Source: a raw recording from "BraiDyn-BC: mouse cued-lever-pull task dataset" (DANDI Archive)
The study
The authors image calcium activity across the dorsal cortex of head-fixed, water-restricted mice over 15 sessions of learning to pull a lever with the right forelimb within 1 s of a tone and hold it for water, while recording behaviour.

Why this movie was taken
It is one excerpt of many sessions, not chosen for its content. Awake female VGluT1-Cre::Ai162 mouse VG1-GC#73, training day 4 (26 of 80 trials rewarded). GCaMP6s in excitatory neurons reports population calcium, not single cells, through the intact skull. Olfactory bulbs top, visual cortex bottom, left hemisphere left. Left panel: blue-excited fluorescence, fixed contrast. Right panel: blue minus violet dF/F (brighter = more active), against each pixel's 25th percentile in the clip, -5.4% (black) to +37.1% (white); some blood-flow signal may remain on vessels. 0 to 59.4 s, 199 frames, about 0.3 s apart, each averaging 9 raw frames, so fast events are blurred. Motion-corrected by the authors; no bleaching correction; scale not recorded. Tones (0.2 s) at 3.8, 8.3, 13.2, 17.8, 22.7, 27.2 s (missed) and 33.9 s (successful pull); water at 34.1 s. Main lever pulls 29.2-29.9, 34.0-39.2, 40.6-44.8 s, then briefer ones; licks 0.1-4.6, 10.3-10.5, 13.7-18.5, 22.1-30.4, 34.0-59.4 s.

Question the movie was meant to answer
How, if at all, does activity across the dorsal cortex relate to tones, lever pulls, licking and reward early in training?

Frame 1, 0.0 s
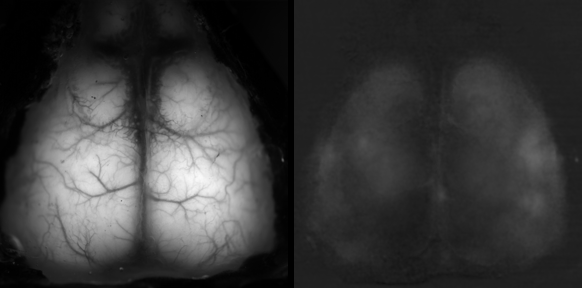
The dorsal cortex is in a middling, patchy state of excitatory activity as the clip opens, about as licking is first recorded at 0.1 s. Glutamatergic neurons across both hemispheres express GCaMP6s, which brightens when spiking and synaptic input raise their calcium. Through intact skull, each point sums many cell bodies, dendrites and axons, and the indicator decays over about a second, so it reports local population drive rather than spikes. The raw view shows the pial vessels and midline sinus, whose blood absorbs light.

Frontal motor areas help plan and drive forelimb and tongue movements, somatosensory areas further back and to the side receive touch and body feedback, retrosplenial cortex flanks the midline, and visual cortex lies at the back. Callosal axons link the hemispheres, and arousal can shift all of them together. The experiment asks which areas respond to tone, pull, lick and water while the association is still poorly learned.

Most cortex sits only a few per cent above its 25th-percentile baseline. The strongest signal, about 9%, is in right far-lateral, probably orofacial somatosensory, cortex, with weaker activity in the left forelimb area and both frontal poles. Whisking, orofacial movement or the first licks could explain this; a single frame cannot decide. The small midline spot follows the sinus and may be residual blood-flow signal.

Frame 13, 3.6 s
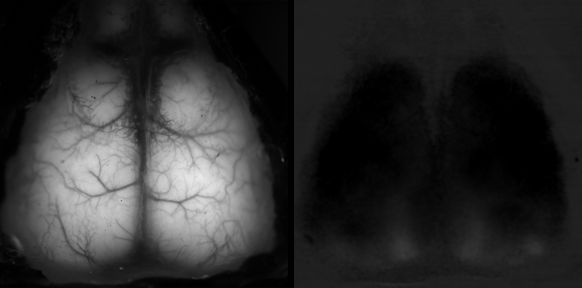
Excitatory populations in both hemispheres switch on and off together during licking, then fall quiet just before the first tone. At 0.3-0.6 s, soon after lick onset, forelimb, lateral frontal and orofacial cortex brighten nearly symmetrically. They fade by 1.2 s. A broader wave jumps up within one frame at 2.1 s, now led by medial frontal, whisker and retrosplenial cortex, and is already falling by 2.4 s. By 3.6 s most frontal and parietal cortex is below baseline. Shared arousal input and callosal coupling probably synchronise the hemispheres, while tongue, jaw and whisker feedback could favour the lateral areas.

Licking spans both the peaks and the trough, so it does not hold cortex at a steady level. The trough probably reflects reduced firing as calcium clears, though imperfect blood-flow correction could deepen it. It begins by 3.3 s, before the 3.8 s tone, so the tone cannot have caused it.

As anterior areas fade, paired posterior-medial patches, in visual or adjoining retrosplenial cortex, brighten at 3.0 s and weakly persist. The olfactory bulbs brighten a few tenths of a second after each cortical pulse, perhaps with sniffing, which was not measured here.

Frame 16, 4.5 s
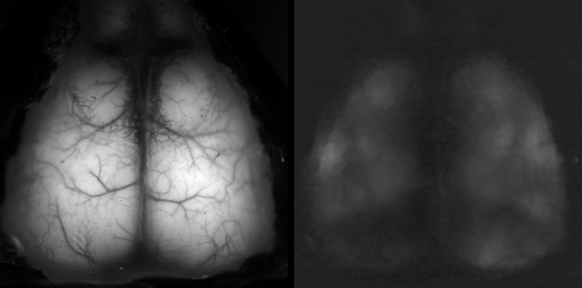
Excitatory populations rebound from the trough across both hemispheres just after the first tone, but the tone is not clearly the cause. At 3.9 s, around tone onset, frontal and parietal cortex are still suppressed while posterior, mostly visual, cortex has risen modestly on both sides. By 4.2 s frontal and parietal cortex are back above baseline, and by 4.5 s activity concentrates in paired lateral, probably orofacial somatosensory, patches at about 10%, with weaker frontal, forelimb and parietal signal. Cortex beside the midline stays low, and a posterior patch remains mainly on the right.

The tone could have aroused the mouse or triggered whisker and face movements that feed back to these areas; tones alone evoke whisker and whole-body twitches in other mice (PMC13326863). However, similar bilateral surges peaked at 0.3 and 2.1 s without a tone, so another was plausible now. Licking continues until 4.6 s, and no main lever pull is recorded here, so forelimb reaching is an unlikely driver. Whether later missed tones evoke the same pattern will be a better test.

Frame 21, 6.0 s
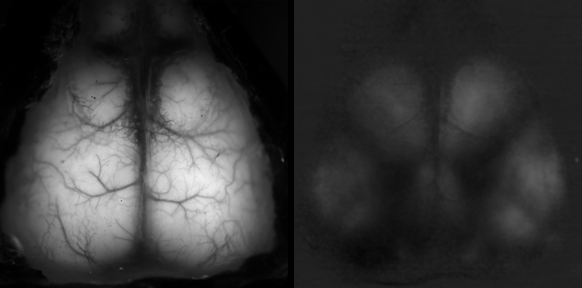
Excitatory activity switches from a lateral pattern to a different, mainly medial-frontal and posterolateral one after licking ends at 4.6 s. Lateral frontal and probable orofacial somatosensory cortex stay active through 5.1 s while medial and parietal cortex fade, then dim by 5.4 s. Loss of tongue and jaw drive plus slow GCaMP6s decay could explain this, though earlier pulses also faded during licking.

At 5.7 s, with parietal cortex deeply suppressed, a right posterolateral patch, perhaps lateral visual or auditory cortex, rises along with weak medial frontal activity. By 6.0 s medial frontal (probably secondary motor) cortex and lateral sensory cortex are active on both sides, more strongly on the right, with faint paired retrosplenial patches. The limb sensorimotor region between them stays low.

No lick, lever pull or new tone accompanies this switch, and the missed tone was about 2 s earlier, so a direct tone response is unlikely. The load sensor recorded about average body movement over these 2 s, so a large postural change is unlikely too. Spontaneous activity through long-range corticocortical connections, or whisking too light to load the sensor, is more plausible.

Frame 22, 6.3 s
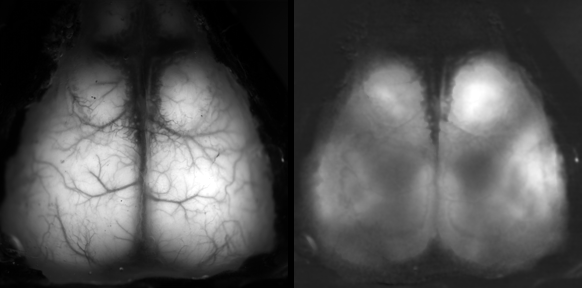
Excitatory populations across nearly the whole dorsal cortex surge together within about 0.3 s, amplifying the pattern that began to emerge at 6.0 s. Right medial frontal, probably secondary motor, cortex rises from roughly 10% to the top of the scale. Right lateral somatosensory cortex follows closely, while the matching left areas rise less. Paired retrosplenial strips climb to about 20%. The limb-parietal territory reaches about 10% and visual cortex 7-12%, the smallest rises, so the drive is widespread but uneven.

The uncorrected fluorescence jumps by about as much, and the olfactory bulbs stay dim, which argues against an illumination shift or a blood-flow correction artefact. No lick, lever pull or new tone occurs, the missed tone was 2.5 s earlier, and recorded body movement over 6-8 s is only half the session average. Gross movement is therefore an unlikely driver. A spontaneous synchronous discharge, or an arousal burst with whisking, is likelier, acting through neuromodulatory, thalamic and corticocortical inputs. Some GCaMP6 mouse lines show large, brief epileptiform events (PMC5604087); this single event cannot be assigned to that class. The right bias could reflect one-sided facial movement, but this cannot be tested here.

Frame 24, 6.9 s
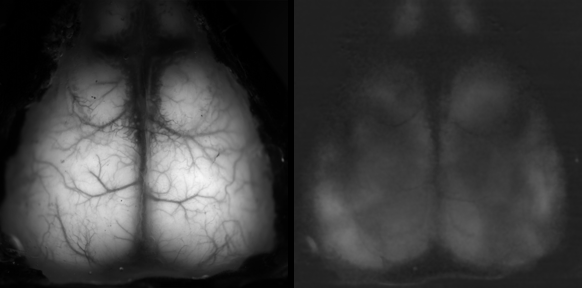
Excitatory populations lose most of the surge within about 0.6 s, so it was a brief burst rather than a lasting change in cortical state. Right medial frontal cortex falls from the top of the scale to roughly half by 6.6 s, and is only modestly above baseline by 6.9 s. Lateral sensory cortex fades more slowly, and the right-sided bias disappears: the left posterolateral strip, probably posterior somatosensory to lateral visual or auditory cortex, is now the most active area. Ongoing sensory feedback could sustain these areas after the frontal drive ends, though different decay rates could give the same pattern.

The frontal signal halves in about 0.3 s, at the fast end for GCaMP6s, whose mean half-decay in other transgenic mice is about 0.4-0.65 s with wide spread (PMC4177405). Firing must have stopped abruptly, and a blood-flow contribution could have sharpened the fall. The olfactory bulbs brighten as cortex dims, perhaps with sniffing, which was not measured. No lick, lever pull or new tone marks this ending, and recorded body movement is low, so it fits a self-limiting spontaneous burst or a brief facial movement.

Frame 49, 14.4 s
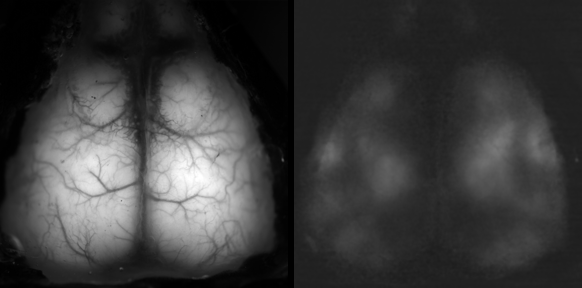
Excitatory populations pass through several quiet spells with brief rises between them, then swap one bilateral pattern for another around the third missed tone. Lateral frontal and orofacial cortex is deeply suppressed from 7.5 to 8.1 s, while paired medial visual patches stay active. Within about half a second of the second missed tone (8.3 s), a modest rise of about 5% spreads over limb, frontal and posterior cortex at 8.7 s; it is gone by 9.3 s. Shortly after the brief 10.3-10.5 s licks, lateral cortex is active at 10.8 s, more on the right, but parietal and visual areas are below baseline by 12.0 s.

At tone onset, 13.2 s, medial frontal and lateral, probably whisker somatosensory, cortex is active, about 15% on the right, while limb territory between them stays low. This resembles the tone-free, lick-free 6.0 s pattern and is probably too early to be tone-driven; little body movement is recorded, so whisking or arousal is likelier.

By 14.4 s, with licking resumed at 13.7 s, medial frontal drive has gone. Lateral frontal and probable orofacial cortex is active with paired limb-parietal areas. Recorded body movement has risen to 1.5 times average, so limb or postural adjustment plus tongue and jaw feedback probably explain this; the tone may have contributed, but no lever pull followed.

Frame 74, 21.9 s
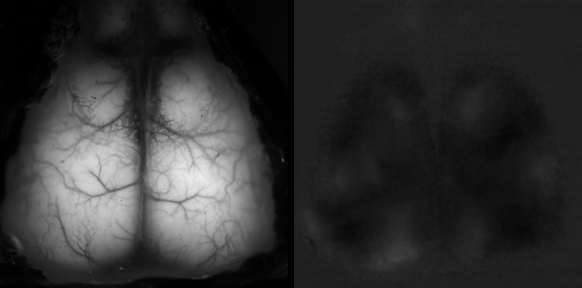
Excitatory populations alternate between two bilateral patterns during one licking bout, then fire a midline burst after licking stops and sink into a quiet state. At 15.6 s lateral frontal, probable orofacial and limb-parietal cortex is active while medial and posterior cortex is suppressed. By 16.8 s, still licking, medial frontal and lateral sensory cortex is active instead and the limb territory is low. This weakens my earlier link between that second pattern and lick-free periods; shifting arousal or whisking may select it.

That pattern has collapsed by 17.4 s. Just after the fourth tone, at 18.0 s, medial frontal, whisker, retrosplenial and visual cortex rise together, and limb and orofacial areas join by 18.3 s. The tone may have driven this, and no lever pull followed.

Lateral frontal cortex remains active, near 8%, until 19.2 s, after licking stopped at 18.5 s, so it is not purely lick-driven. At 20.1 s paired retrosplenial strips flash to about 15%, with medial frontal and left whisker cortex, one of the strongest retrosplenial events so far. No tone, lick or lever pull occurs and body movement is low, so this is probably internally generated. Activity then passes to medial visual cortex at 21.0 s before widespread suppression at 21.9 s.

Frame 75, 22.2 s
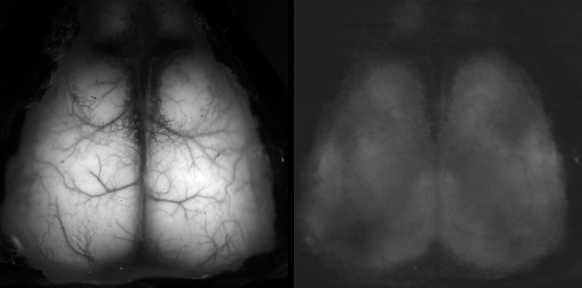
Excitatory populations across both hemispheres leave the quiet state almost together within about 0.3 s, as licking resumes at 22.1 s and before the 22.7 s tone. Most cortex moves from slightly below baseline to roughly 5-10% above it. The rise is nearly even: orofacial, forelimb, limb-parietal and lateral frontal cortex, together with paired retrosplenial strips, each gain about 8-11 percentage points, and medial frontal cortex only slightly less. Left posterolateral, probably lateral visual, cortex lags. Tissue around the anterior midline sinus and outside the brain barely changes, which argues against a uniform illumination shift.

The tone cannot have caused this rise, so any response to it will start from an already active cortex. Lick-related motor drive and tongue or jaw feedback probably contribute, but recruitment of retrosplenial and much of visual cortex suggests a broader arousal or movement signal; recorded body movement is above average over 22-24 s. That shared input may help start licking or simply accompany it; at this frame rate their order is unresolved.

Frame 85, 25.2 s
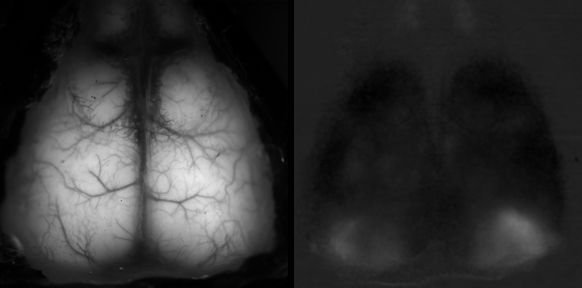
Excitatory activity shifts from frontal and lateral cortex to limb areas and then to visual cortex, all within one licking bout. At 22.8 s, around tone onset, retrosplenial and visual drive has collapsed while lateral frontal and orofacial cortex stays active. Frontal and parietal areas strengthen by 23.1 s. By 23.7 s, about 1 s after the tone, paired limb somatosensory areas peak near 20-25%, with compact foci probably in the forelimb areas. Recorded body movement is 1.5 times average over 22-24 s, so limb adjustment or an incomplete pull attempt probably drives this, but no lever pull is recorded, and the bilateral pattern does not single out the right forelimb. The tone may contribute, as at 14.4 s, though a similar pattern at 15.6 s lacked a new tone.

At 24.0 s, as the limb signal begins to fall, a wave crosses visual and posterolateral cortex on both sides, reaching about 23% on the right. Anterior activity then fades into a deep trough by 25.2 s, with little body movement, leaving paired visual patches, stronger on the right. This echoes 3.0-3.9 s and suggests separately timed visual drive, perhaps from eye movements or internal state. Vessels brighten at 23.1 s, so some blood-flow signal remains.

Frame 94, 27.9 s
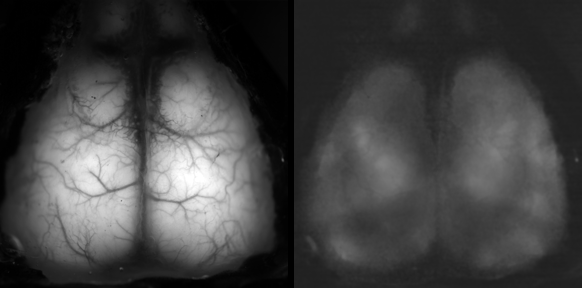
Excitatory populations go through one weak rise and fall, then rebound strongly after the missed 27.2 s tone, all during continuous licking. At 25.8 s the hemispheres briefly uncouple: left medial frontal and lateral somatosensory patches recover while the matching right cortex stays suppressed and right visual cortex remains active. By 26.4 s both limb-parietal areas are modestly active, but most cortex is low again by 27.0 s, before the tone.

By 27.6 s, about 0.4 s after tone onset, both hemispheres have risen broadly, with a left posterolateral focus in probable lateral visual cortex. By 27.9 s paired limb somatosensory areas dominate, with the left more focal. Limb activity has risen within about 1 s of all six tones so far, weakly (about 5%) after the 8.3 s tone and most strongly after 22.7 s. This strengthens the case for tone-triggered arousal or limb movement. However, most of those rises began from a quiet cortex, and similar rises occur without tones, so the link is suggestive rather than proven. The main pull starts only at 29.2 s; early limb preparation is possible but unproven.

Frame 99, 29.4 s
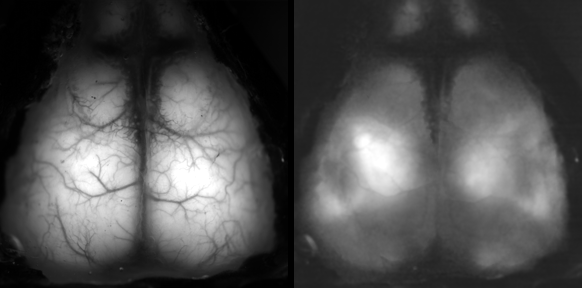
Excitatory populations move from a two-sided limb signal to a strong left-sided one as the right forelimb pulls the lever at 29.2 s. From 28.2 to 28.8 s, paired medial patches, probably hindlimb or trunk somatosensory cortex, climb steadily to about 28% on the left and 22% on the right, while frontal cortex dims. Recorded body movement is twice the session average over 28-30 s, so this probably reflects postural bracing or small limb movements before the lever moves enough to register.

By 29.1 s left activity spreads forward and sideways into probable forelimb cortex, and by 29.4 s that area has more than doubled, from 16% to the top of the scale at its centre, with a compact anterolateral focus. Right forelimb cortex also rises, but only from 11% to 20%. That excess is expected if crossed motor output and paw feedback dominate on top of a shared drive. One frame cannot separate command from feedback, and the 29.1 s average may include pull onset.

Posterolateral cortex, probably whisker or neighbouring areas, and the olfactory bulbs also brighten on both sides, suggesting accompanying whisking, sniffing or arousal. Ongoing licking alone cannot explain the asymmetry. The pull comes 2 s after the tone, too late for reward.

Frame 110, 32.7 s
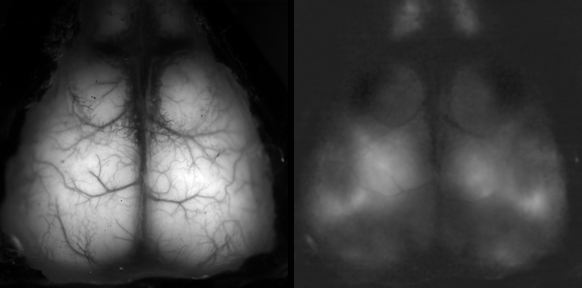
Excitatory populations hold a strong two-sided, left-dominant limb response past the unrewarded pull, then let it decay. At 30.0 s, around lever release (29.9 s) and a brief second pull (30.2 s), left forelimb sensorimotor cortex sits at the top of the scale and the right is near 29%. Frontal and lateral, probably orofacial, cortex also rises on both sides while visual cortex stays low, so the movement recruits a wide but selective network.

By 31.2 s, with licking over since 30.4 s, frontal and orofacial drive has faded. The left peak has shifted from the anterolateral forelimb focus toward medial, probably hindlimb or trunk, cortex, which is still at the top of the scale. Right limb cortex is unchanged at about 26-30%, so the smaller asymmetry comes from the left forelimb fading, not from new right-sided activity. Persistence for more than a second after release outlasts typical GCaMP6s decay. Recorded body movement peaks here at 2.6 times average, so bracing or paw repositioning probably sustains the limb areas.

By 32.7 s limb signals have roughly halved, posterolateral, probably whisker-related, strips persist, and lateral frontal cortex is at or below baseline. Lost tongue and jaw drive may contribute, but vessels change from bright to dark, so blood flow may deepen this trough.

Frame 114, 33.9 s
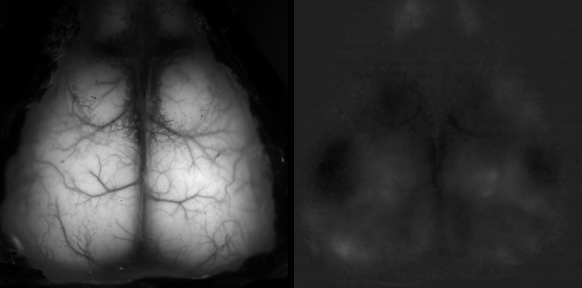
Excitatory populations across both hemispheres finish quietening after the unrewarded pull, so the successful trial starts from a low state. Limb sensorimotor and posterolateral activity fades steadily over about 1 s, slowly enough for GCaMP6s decay after firing falls. Visual cortex rises slightly at 33.0 s, then dims too. The frontal trough deepens through 33.6 s, and lateral, probably orofacial or whisker, cortex drops below baseline on both sides by 33.9 s, with neither licks nor main pulls recorded. The olfactory bulbs fade as well, perhaps as sniffing or arousal subsides.

At 33.9 s, around tone onset, only a small left posterior patch, probably visual cortex, and faint right limb and lateral frontal signals stand out. Left forelimb cortex shows no build-up going into the 34.0 s pull, unlike the paired limb activity that climbed for about a second before the 29.2 s pull. This fits a rapid reaction or a chance pull near the tone, though each frame averages 0.3 s, so preparation shorter than that would be hidden and the frame may even include pull onset. A rise from here will be easier to read than those on already active cortex.

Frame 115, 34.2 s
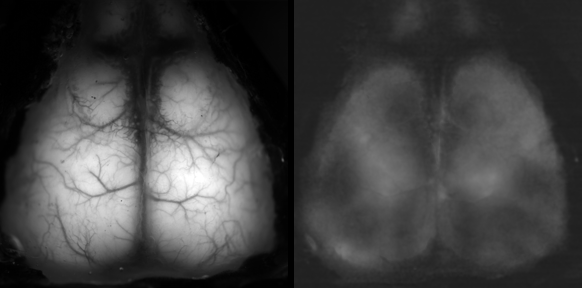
Excitatory populations leave the quiet state together across both hemispheres within about 0.3 s, as tone (33.9 s), pull and licking (both 34.0 s) and water (34.1 s) arrive almost at once. Most cortex rises from near baseline to roughly 5-12%. Paired limb-parietal areas rise most, with lateral frontal cortex also recruited. Medial frontal and lateral, probably whisker, cortex lag, and the olfactory bulbs barely change, so this is not a uniform illumination shift.

A compact left anterolateral focus reappears in probable forelimb cortex, near the site active in the 29.2 s pull, which fits crossed motor output or paw feedback. It is faint, however, and the right limb area is as active as the left, so the early response is mostly shared. Tone-triggered arousal, postural bracing and tongue or jaw drive probably combine. Water came so late that it is unlikely to have started the rise, but it may contribute. The brighter midline sinus suggests some blood-flow signal remains.

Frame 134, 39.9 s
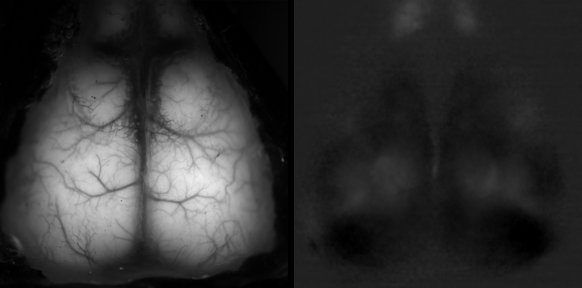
Excitatory populations sustain a nearly symmetric limb and orofacial network through the rewarded pull, then collapse around lever release at 39.2 s. Paired medial patches, probably hindlimb or trunk somatosensory cortex, peak at 34.8 s near 26% on both sides. They weaken to below 10% by 36.9 s, peak again at 37.8 s and decline from 38.4 s, so the 34.0-39.2 s pull does not impose a steady level. Recorded body movement is about twice average through both peaks, so renewed bracing or paw adjustment probably drives the second one. Unlike the 29.2 s pull, this one lacks left dominance, so right forelimb drive is only part of the signal. The midline sinus flashes at 34.5 and 37.8 s, so blood flow inflates the start of each rise.

Compact far-lateral foci, probably tongue or jaw cortex, appear by 35.1 s and weaken by 37.2 s, consistent with vigorous drinking. Tone, reward and movement remain inseparable.

At 39.9 s licking continues, yet most cortex is low and both visual areas are deeply suppressed. Lost limb drive or falling arousal could contribute, and blood flow may exaggerate the trough. The olfactory bulbs stay bright, having followed cortex with a lag, which argues against uniform dimming.

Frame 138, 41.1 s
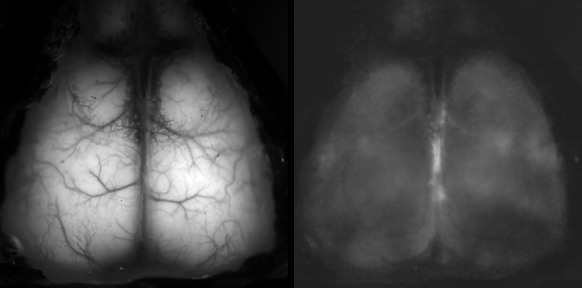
Excitatory populations across both hemispheres leave the trough together as the third main lever pull begins at 40.6 s, but blood flow probably contaminates this rise. Frontal and lateral cortex is most suppressed at 40.2 s, while a left posterior, probably visual, patch recovers alone. Faint medial frontal activity at 40.5 s could be early motor drive.

By 40.8 s medial frontal and lateral, probably whisker or orofacial, cortex has risen on both sides. By 41.1 s most cortex is roughly 5-10% above baseline, with small forelimb and lateral foci stronger on the right; right visual cortex lags. Right-forelimb drive alone should favour the left, so shared arousal, bracing or facial movement is likelier. Licking was already under way, so its onset cannot explain the surge.

The midline sinus, which holds blood rather than neurons, brightens to about 20%, far more than cortex, and branching veins appear, as happened at the 34.0 s pull. No sideways image shift remains that could explain this, so a change in venous blood with effort is the likeliest source, although movement in depth is not excluded. It could inflate the broad component. The olfactory bulbs, still fading after the last pull, do not share the rise, so the change is not uniform.

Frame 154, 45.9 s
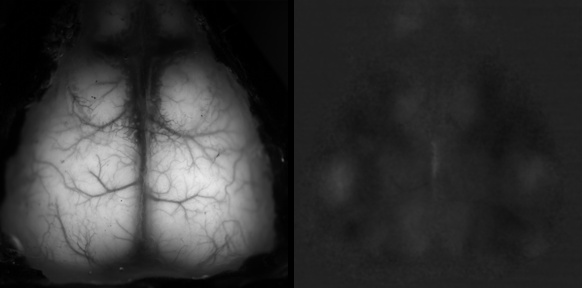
Excitatory populations settle into the paired limb pattern during the third main pull, then lose it around release at 44.8 s, much as in the rewarded pull. By 42.0 s both medial, probably hindlimb or trunk somatosensory, areas are strongly active, with small far-lateral foci in probable tongue or jaw cortex. The limb patches outlast the fading sinus signal at 42.6 s, so blood flow alone is unlikely to explain them. They dip at 43.2 s, when right medial frontal and right lateral cortex lead, blend into a broader rise at 43.5 s and peak again at 44.1-44.4 s, suggesting repeated bracing or paw adjustment during one pull.

No new tone or water is recorded, so this network needs neither; posture, limb effort and continued licking are likelier drivers, and body movement is recorded at 1.5 times average. Left dominance is again weak.

Probable whisker cortex is suppressed at 42.6 s, but by 45.9 s it is the most active area, especially on the left, while limb cortex is near baseline and lateral frontal cortex at or below it. Licking continues, so its end cannot explain the collapse. The olfactory bulbs dim too, perhaps with falling arousal.

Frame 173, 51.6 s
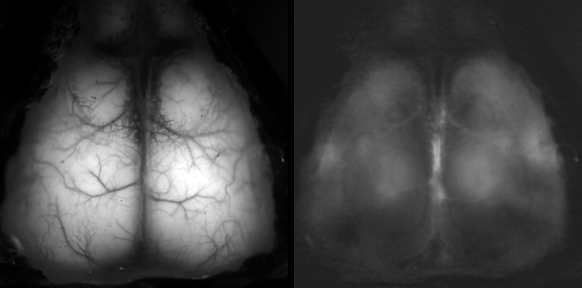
Excitatory populations in the two hemispheres cycle through limb-orofacial, visual and midline patterns during continuous licking, so drinking does not hold one network on. Three brief lever pulls punctuate this stretch, and each brings back the limb-orofacial pattern. During the first (46.1-46.9 s) paired limb and lateral frontal areas are active at 46.5-46.8 s, with probable tongue or jaw cortex stronger on the right. By 47.7 s they fade, and a left posterior, probably visual, patch rises. Activity spreads across both hemispheres at 48.6 s with the second pull (48.5-48.8 s), and forelimb foci appear on both sides by 48.9 s; by 49.8 s mainly visual patches remain, stronger on the right. By 50.7 s medial frontal and retrosplenial cortex are modestly active, while limb-parietal cortex is suppressed.

Probable whisker cortex dips locally on the left at 47.7 s, after being active at 45.9 s, and on the right at 49.8 s. Reduced whisker input or local inhibition could explain this, as could delayed blood-volume change.

The third pull (51.1-51.9 s) restores the limb-orofacial pattern strongly from 51.3 s. No tone or water is recorded, so lever movement and bracing are the likeliest drivers. It is not left-dominant, though bright sinus and veins show that blood flow inflates the rise.

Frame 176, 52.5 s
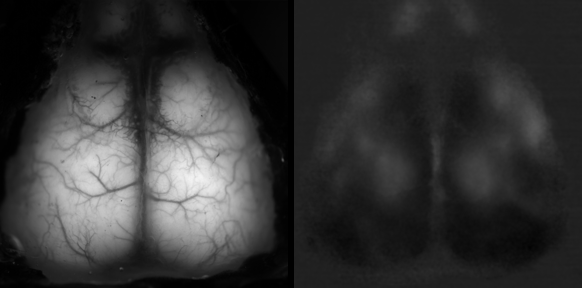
Excitatory populations let the limb-orofacial burst collapse as the brief lever pull ends at 51.9 s, and the areas switch off in sequence rather than together. The far-lateral foci, probably tongue or jaw cortex, already weaken by 51.9 s, while the paired medial patches, probably hindlimb or trunk cortex, sharpen and the right one peaks. Smaller foci just anterolateral to them, probably forelimb cortex, remain visible on both sides at 52.2 s. The limb signal holds as the sinus and vein signals fade, so blood flow alone does not explain it. Lever holding with bracing is a likelier cause, although the right forelimb pulls and the stronger limb patch is on the right.

By 52.5 s limb cortex is only modestly active and a right lateral frontal-orofacial strip is now the strongest cortical signal. Medial frontal cortex is below baseline and visual cortex is suppressed on both sides. Licking continues, so its end cannot explain the collapse; lever release fits better, with falling arousal or delayed blood-volume change perhaps deepening the trough, as after 39.2 s. The olfactory bulbs brighten meanwhile, following the cortical rise with a short lag, so the dimming is not uniform.

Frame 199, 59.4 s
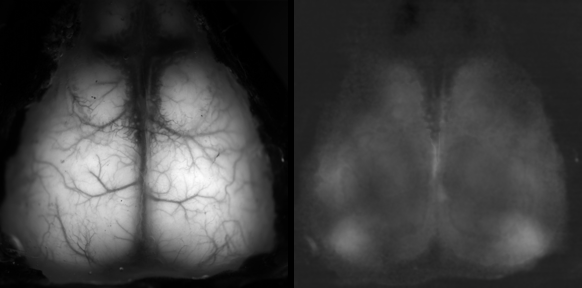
Excitatory populations keep alternating between limb-orofacial and visual patterns as licking continues, with no tone or water recorded. The limb burst decays into a low state by 53.4 s, then limb and lateral frontal areas return on both sides at 54.0-54.6 s, more strongly on the right, with a brief pull at 53.8-54.1 s. By 55.8 s this reverses: compact paired posterolateral patches, probably lateral visual cortex, are active with left whisker cortex, and limb cortex is near or below baseline. Eye movements, whisking or internal state could select this pattern.

A diffuse rise at 57.0 s accompanies another brief pull at 56.8 s, then gives way to one of the deepest troughs at 58.2 s, with medial visual cortex relatively spared. From 58.8 s both hemispheres rebound, led by the same visual patches and left whisker cortex, with medial frontal and retrosplenial cortex also active by 59.4 s. A pull is recorded at 59.4 s, but the rebound began earlier. Bright veins at 57.0 s and the sinus at 59.4 s suggest blood flow inflates these broad rises, but not the compact patches.

Across the clip, every recorded pull comes with limb activity, and body movement tracks it closely, whereas tone and reward effects remain inseparable from movement and arousal.

